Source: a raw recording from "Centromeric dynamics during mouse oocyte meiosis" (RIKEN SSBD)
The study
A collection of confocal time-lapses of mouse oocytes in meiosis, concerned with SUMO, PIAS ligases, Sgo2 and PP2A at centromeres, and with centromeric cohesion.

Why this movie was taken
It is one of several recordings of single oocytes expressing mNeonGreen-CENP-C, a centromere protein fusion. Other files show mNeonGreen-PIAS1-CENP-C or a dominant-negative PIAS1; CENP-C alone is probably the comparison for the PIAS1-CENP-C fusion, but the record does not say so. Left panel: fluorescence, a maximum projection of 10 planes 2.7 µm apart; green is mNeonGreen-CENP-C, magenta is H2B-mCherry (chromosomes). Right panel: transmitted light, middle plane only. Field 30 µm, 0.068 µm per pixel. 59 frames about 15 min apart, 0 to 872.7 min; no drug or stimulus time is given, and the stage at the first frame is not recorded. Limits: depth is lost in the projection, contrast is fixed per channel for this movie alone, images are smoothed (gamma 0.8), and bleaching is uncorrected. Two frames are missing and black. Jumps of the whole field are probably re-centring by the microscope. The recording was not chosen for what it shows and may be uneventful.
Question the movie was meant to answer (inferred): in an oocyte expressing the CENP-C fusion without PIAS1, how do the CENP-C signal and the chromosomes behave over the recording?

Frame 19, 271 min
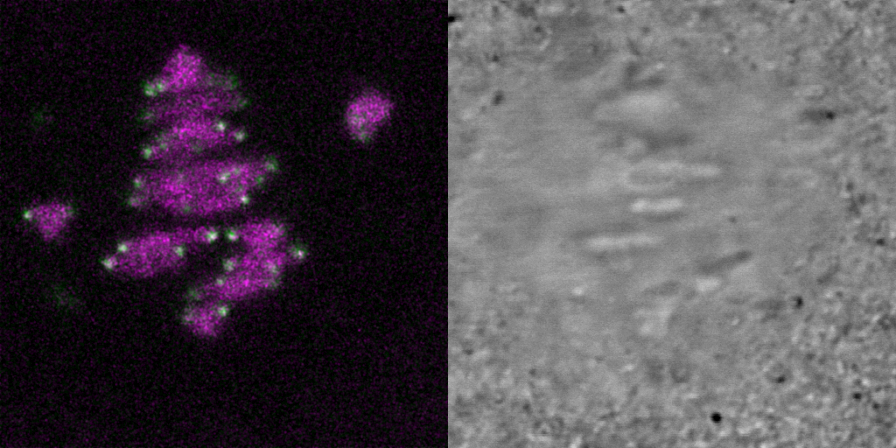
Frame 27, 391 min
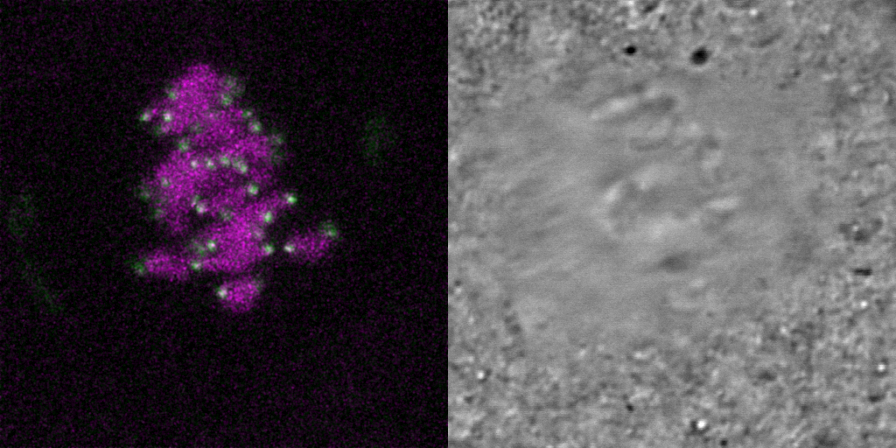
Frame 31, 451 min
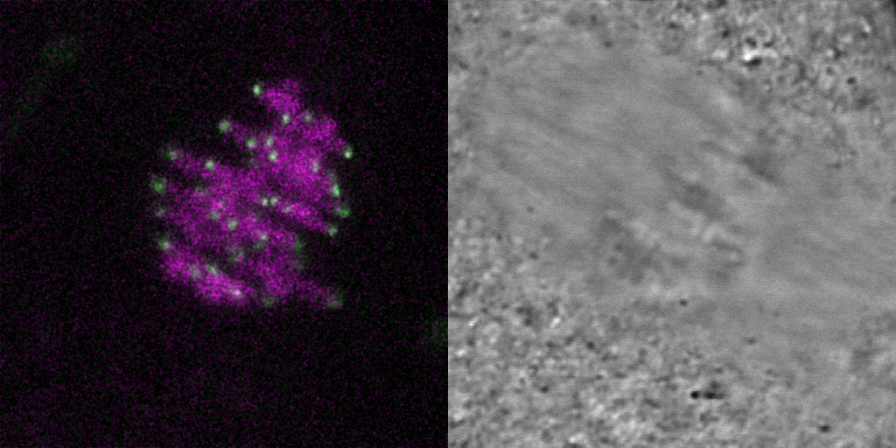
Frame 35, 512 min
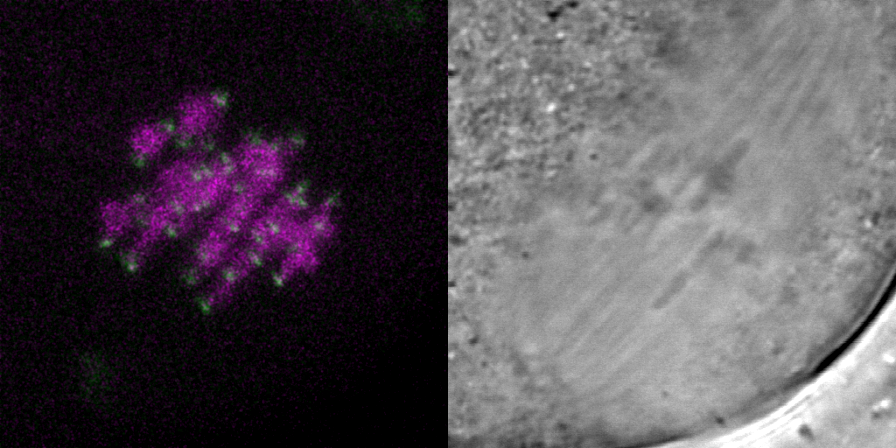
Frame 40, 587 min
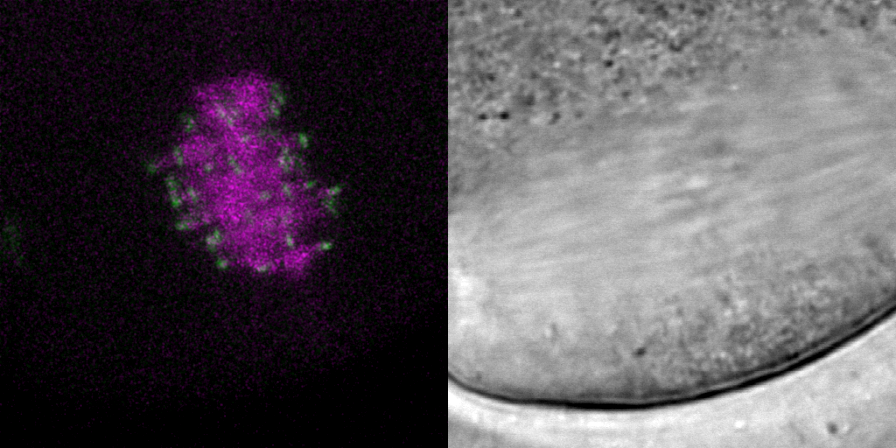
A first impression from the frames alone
Bivalents may be slowly stretched during the hold, from about 6-8 to about 9-10 µm between opposed centromeres. Seen: the clearest tip-to-tip CENP-C pairs are roughly 6-8 µm apart around 271-286 min. Several apparent rows span roughly 9-10 µm at 662 and 873 min, with thin, tapered H2B extensions behind the foci. Known: chiasmata and arm cohesion resist kinetochore pulling. Inference: sustained tension may draw out pericentromeric chromatin or let chiasma links slip gradually, a meiotic analogue of cohesion fatigue, without triggering anaphase. The main rival is that rows late in the movie are two offset bivalents overlapping in projection. Tilt of the spindle toward the image plane could also add apparent length.

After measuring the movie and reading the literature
Centromere groups drift apart; chromosome stretching unproven
In one mouse egg cell held before its first division, the two opposed groups of centromeres end about 1.5 micrometres further apart in the flattened image, but the long chromosome rows taken as stretched pairs are about as common as chance alignment would give, so stretching of single chromosome pairs is not shown.

What cannot be done comes first. The movie is a projection, so the length of a single bivalent in depth is not measurable. A shuffle test also shows that pairing foci by row has no power here: even at 4-9 µm, where true bivalents must lie, same-row pairs are no commoner than chance. The claim that individual bivalents lengthen can be neither confirmed nor refuted.

What is seen is one oocyte held in metaphase I. Centromeres stay at the outer ends of the plate, the spindle moves to the cortex, and no anaphase appears in the frames viewed. None of the five other movies opened shows a comparable hold.

The rows of 9-10 µm that prompted the finding are not evidence of stretch. At least one is present in 5 of 5 frames at 286-346 min and 7 of 7 at the end. Their numbers, 6.4 and 20.3 per frame, are close to the 5.7 and 18.9 expected when one side is shifted sideways. The middle of the movie (frames 39-45) exceeds chance somewhat, 13.4 against 9.9. The longest row is about 11.4 µm at both ends of the window.

A smaller shift is seen. Fitting all foci as two opposed groups along the spindle fibres gives 4.5 µm early and 6.0 µm late. It exceeds 5.3 µm in 0 of 5 early frames and 14 of 14 frames from 46 on, and survives turning the axis.

Projection could produce much of this. A spindle tilted by 30-40 degrees early would look that much shorter, and this spindle swings widely as it migrates. Two measurements go against tilt and ordinary stretching as the whole story. The ratio of centromere separation to chromatin spread, which tilt should not change, rises from 1.86 to 2.44 by frames 39-45. And this continues to about 9-10 h after envelope breakdown, beyond the 3-4 h stretching phase cited in PMC7363986. Tightening of the plate can raise that ratio without any stretch, and from frame 39 it is flat (2.44, 2.54, 2.46), so the last hours need no centromere-specific lengthening. Chromatin behind the outer foci thins relative to the plate, but gamma, colour bleed and crowding confound it.

Values overlap two dividing siblings and exceed a third, whose foci were poorly detected.

The mechanism, elastic thinning or slipping chiasmata, is untested; no scattering supports slipping. The nearest opened work is PMC3816256, on regulated bivalent stretching across genotypes. A slow drift within a hold was not found in print, but it rests here on one oocyte. Z-stacks of several held oocytes would decide it. I score it low.

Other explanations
1. Chance alignment in projection for the 9-10 µm rows: about 90%. For: observed close to shuffled counts. Against: excess in frames 39-45 (13.4 vs 9.9 per frame), and the method has no power at pair level.
2. Tilt contributes materially to the group shift: about 50%. For: large rotation, effect size. Against: ratio rise up to frame 45.
3. Real slow elastic lengthening or pericentromeric thinning during the hold: about 25%. For: group shift, ratio rise to about 9-10 h after GVBD, H2B behind outer foci falling about 0.65 -> 0.50 of the plate reference. Against: ratio flat from frame 39; H2B profile confounded by gamma, green bleed and central crowding; no z.
4. Chiasma or cohesion slippage: about 5%. For: only the elapsed time and shift. Against: no scattering or univalents identified; not specifically tested.
5. Detection change (late foci dimmer, streaked): may shift values; about 15% as main cause.

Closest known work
Nearest opened: PMC3816256 (passages). Sgol2 in mouse oocytes limits bivalent stretching through MCAK, with live inter-kinetochore distances. Same: live metaphase I centromere separation. Differs: compares genotypes, not hours of a hold. Left as new: only a possible slow drift with time in one held oocyte, unproven.
PMC7363986 (passages): cites Yoshida 2015 for a stretching phase about 3-4 h after GVBD; no long hold.
PMC5665484 (passages): inter-homologue kinetochore stretch; biorientated bivalents shorten by about 68% when tension is lost with monastrol. Single times, not drift.
PMC6063951 (passages): centromere-kinetochore stretch asymmetry in MI before and during spindle migration.
PMC3149067 (passages): extended mitotic metaphase in HeLa gives a mild rise in inter-kinetochore distance, then scattering. Same idea as fatigue; mitosis, and scattering is not seen here.
PMC4755749 (passages): precocious bivalent disintegration in human oocytes. PMC9858517 (passages): actin limits chromatid separation, aged eggs. PMC5347135 (abstract only): bivalent inter-kinetochore distance increases with age in human eggs.

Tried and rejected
Interior foci as proof that a row is several bivalents: withdrawn, since foci from other depths fall inside any long row by chance. Replaced by the sideways-shift null. One-to-one pair matching (median 4.60 -> 6.19 µm): not relied on, same lack of pair-level power. Axis from maximum bimodality: rejected, often across the plate; H2B-texture axis: incoherent late. Same-row pair correlation: no clean peak. H2B plate width: no trend, 5.5-7.3 µm. Outermost-focus ratio 2.65 -> 3.40 agrees with the all-foci ratio but is noisier. Sister splitting: not judged, streaks mimic it.

